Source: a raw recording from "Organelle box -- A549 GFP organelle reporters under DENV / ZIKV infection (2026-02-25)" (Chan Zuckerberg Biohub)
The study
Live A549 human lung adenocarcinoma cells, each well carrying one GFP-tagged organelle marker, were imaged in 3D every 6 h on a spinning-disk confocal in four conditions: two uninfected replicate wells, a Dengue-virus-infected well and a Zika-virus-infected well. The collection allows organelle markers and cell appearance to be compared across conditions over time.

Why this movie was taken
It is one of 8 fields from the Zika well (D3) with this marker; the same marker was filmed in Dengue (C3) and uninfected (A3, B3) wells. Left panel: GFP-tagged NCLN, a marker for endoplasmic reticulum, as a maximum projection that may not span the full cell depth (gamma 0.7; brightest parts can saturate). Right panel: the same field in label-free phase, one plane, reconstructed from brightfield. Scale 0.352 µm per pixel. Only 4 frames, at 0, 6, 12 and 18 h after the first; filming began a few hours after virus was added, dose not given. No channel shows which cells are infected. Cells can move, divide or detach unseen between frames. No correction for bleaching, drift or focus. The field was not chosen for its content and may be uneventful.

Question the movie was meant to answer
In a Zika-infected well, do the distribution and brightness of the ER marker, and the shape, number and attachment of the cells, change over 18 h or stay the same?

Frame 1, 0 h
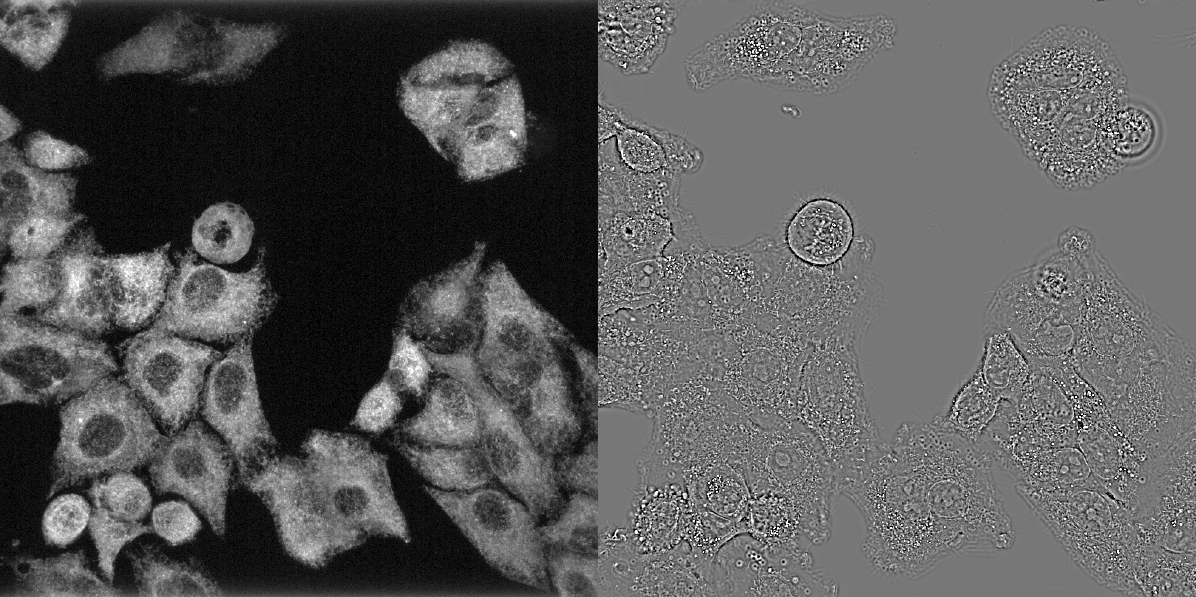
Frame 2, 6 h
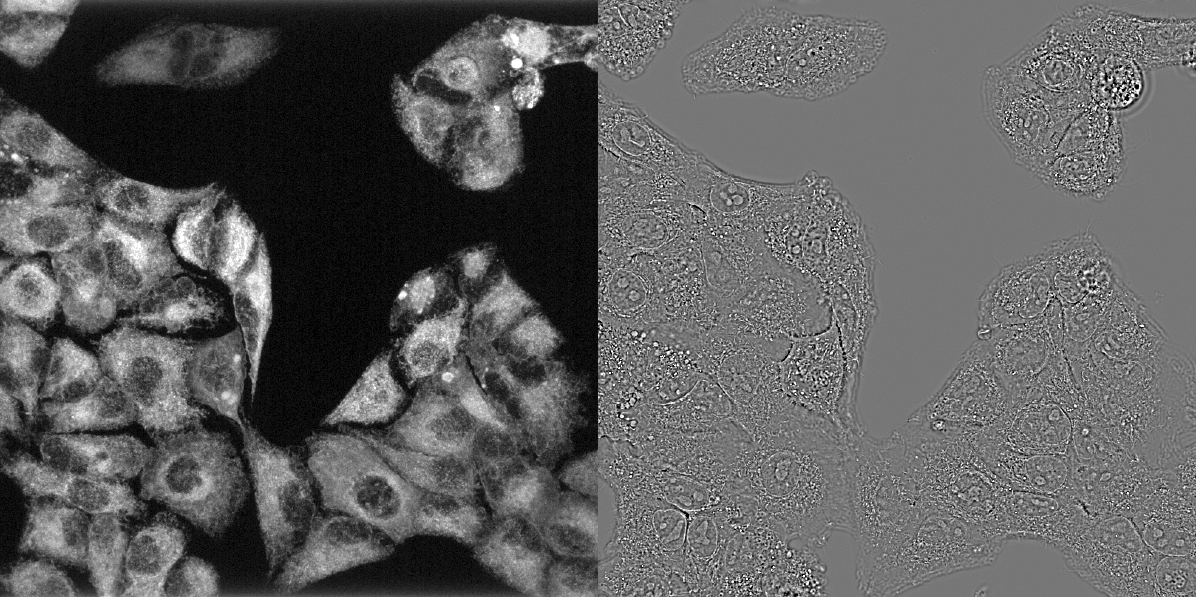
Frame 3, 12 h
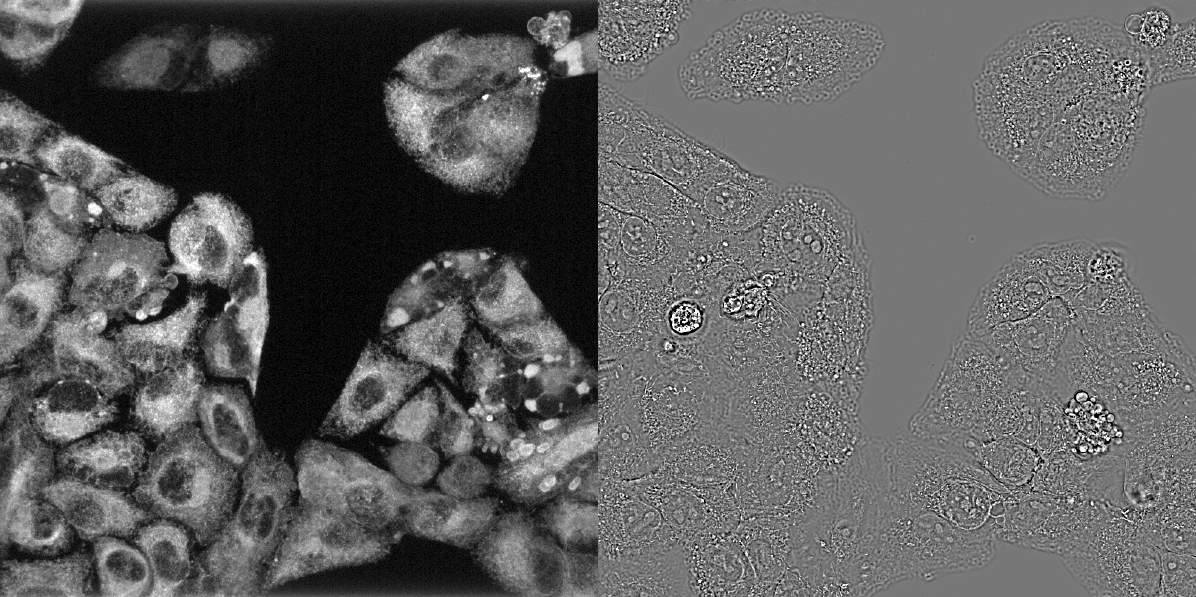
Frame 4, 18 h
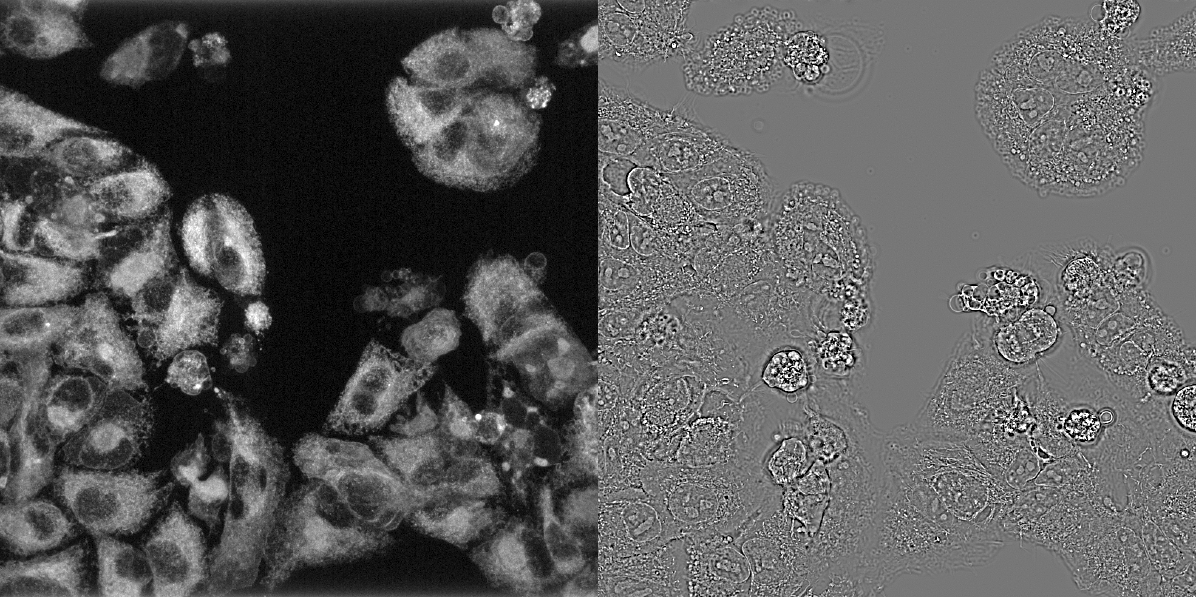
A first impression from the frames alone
ER condenses into one sharply bounded juxtanuclear mass while the nuclear rim and a sparse outer mesh keep some NCLN. The frames show NCLN in a dense compact body that indents the nucleus into a crescent. The rest of the cytoplasm is almost cleared, but a thin rim still outlines the nucleus. The ER therefore appears split into a condensed domain, a nuclear envelope and a residual mesh, rather than simply shrunken. In other work Zika gathers ER beside the nucleus. If the mass is a replication domain, a protein of the multipass-insertion machinery is retained in it rather than excluded, which this marker is well suited to show. Organised ER stacks driven by the GFP tag, perhaps promoted by infection, are the main alternative. Infection of these cells is inferred.

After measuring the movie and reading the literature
Infected-well cells pack ER beside the nucleus
In four fields from wells given Zika or Dengue virus, but not in two uninfected fields, some human lung cells showed a dense lump of a fluorescent endoplasmic-reticulum protein against the nucleus, resembling the viral replication compartment already described for these viruses, although no virus was stained.

The decisive test, viral antigen in the same cells, cannot be run here. What follows is about shape, timing and condition only.

The first reader saw ER marked by GFP-NCLN gathered into a compact body beside the nucleus. A dense unsaturated mass is there in 3 of 3 named cells, with half-level areas of about 85-150 µm². Other details hold less widely. One of three nuclei is a true crescent, and in a maximum projection a mass over or under the nucleus would look the same, so indentation is untested. Cytoplasm is clearly cleared on all sampled sides in one of three; in the 12 h cell one side is nearly as bright as the mass.

The masses go with the virus fields examined. After shuffled scoring, 23 strict cell-time observations came from 4 of 4 virus movies (19 Zika, 4 Dengue) and none from 2 of 2 uninfected movies; 20 of 23 were at 12-18 h. The limits are real: one well per virus, few control candidates, less crowded virus fields, repeat cells possible, scoring after the fields had been viewed, and one of three known masses missed. Contrast alone did not separate conditions, nor did a loose texture cut-off well; the strict cut-off was guided by known masses. The late rise in smooth candidates survived matching for intensity.

The best explanation, about 0.8, is the known perinuclear flavivirus replication compartment. The nearest paper opened, PMC10754076, reports Zika and Dengue drawing about half the ER into compartments of 50-300 µm² while the remaining network thins. In A549 cells, one-sided Zika replication clusters are common by 24 h, and calnexin joins such clusters in West Nile infection. Sec61β-GFP, a translocon subunit, marks a dense Zika-associated ER crescent. That our masses are viral is inference.

Death- or stress-related collapse remains the main rival, because dying cells share these fields. A tag artefact alone is unlikely given 0 of 2 uninfected movies, but one released by infection is not excluded. Gamma, resizing and maximum projection would not by themselves place masses mainly in virus fields; they could exaggerate sharp edges and clearing.

What is left as new is small: GFP-NCLN, part of the multipass translocon, lies in these masses. Dengue NS4B colocalises with some ER proteins and not others, so this was not assured. Searches found no earlier report, and the record reports none. With one ER marker, selective retention cannot be separated from bulk ER packing.

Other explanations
1. Generic ER stress or pre-death collapse (about 0.1). For: blebbing and dying cells in the same virus fields, and one strict item looks shrunken. Against: the named cells are spread with a nuclear rim; thapsigargin did not overtly change ER morphology in one study of other cells. Needed test: a non-viral death or stress control; not available.
2. Tag-driven organised smooth ER alone (about 0.03). Against: 0 of 2 uninfected movies with the same marker. A tag effect released by infection is not excluded; electron microscopy and a monomeric tag would be needed.
3. Projection or cell thickness (about 0.03 for the mass itself). A maximum projection does not sum thickness, but a dense layer at any height shows as a mass. The late excess remains within intensity bins for the virus fields. The nuclear "indentation" is a different matter: a mass lying above or below the nucleus would look the same, and no z-stack is available, so indentation is untested.
4. Well or density difference (about 0.04). Foreground at 18 h is 0.82 and 0.74 in uninfected versus 0.49-0.66 in virus fields, so density is not matched. More independent wells needed; not available.
5. Saturation, bleaching or focus: mass pixels are unsaturated and neighbours in the same frame keep a normal reticulum. Focus was not measured; a blur would lower the texture CV, but whole-frame blur does not fit neighbouring sharp mesh.

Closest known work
Nearest: PMC10754076 (opened, passages read): live super-resolution ER imaging; ZIKV concentrates about half the ER in perinuclear compartments of 50-300 µm² with dsRNA and NS proteins, leaves a sparser network, rises from 16 hpi; also DENV. Same: shape, size, both viruses. Differs: marker RR-mNeonGreen, and infection verified there.
PMC13288479 (opened, passages): A549; one-sided ZIKV and WNV vesicle clusters at the centrosome; calnexin included; fixed staining, no NCLN seen in passages.
PMC7708840 (opened, passages): STED in U87; dense crescent-shaped central ER overlapping dsRNA with ERmoxGFP and Sec61β-GFP, a translocon subunit.
PMC13517270 (opened, passages): calnexin/KDEL ER in a toroidal Zika compartment beside the nucleus; NS3 suffices.
PMC6521869 (opened, passages): EMC4 and PDI, but not calnexin, colocalise with DENV NS4B.
PMC7505659 (abstract only): NCLN belongs to the multipass translocon.
Left as new: only that GFP-NCLN is in the mass. Searches 21, 31, 34, 37 returned no paper on NCLN localisation in flavivirus infection.

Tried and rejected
Results that went against the reading:
- Ratio-and-solidity detector did not separate conditions: at rmax >1.5, 18 h counts were ZIKV 12, 9, 9, DENV 11, uninfected 10, 8. Rejected because it fires on ordinary soft juxtanuclear ER, but this means brightness contrast alone is not a virus effect.
- Looser texture cut-off (CV <0.22, ratio >2) hardly separates: 18 h ZIKV 61, 43, 46, DENV 53, uninfected 27, 36. The CV <0.15 cut was chosen after seeing these data, with three known masses as guide.
- ZIKV_2 already had 8 smooth candidates at 0 h against 4 in each control, though none was scored strict.
- The final scoring missed cell A.
- Intensity-matched smooth candidates per field-frame, early to late: Zika 1.0 to 2.7, 1.8 to 5.8, 1.5 to 2.8; Dengue 0.0 to 1.5, 2.0 to 3.5, 1.0 to 2.0; uninfected 0.8 to 0.2, 1.2 to 1.0, 1.0 to 0.0. This is for the reading, but the counts are not deduplicated.
- Phase has no consistent signature at the masses.
Not done: per-cell frequencies, a condition-balanced fully blind score, and backward tracking (6 h gaps). My tool calls ran out before a balanced rescore could be made.

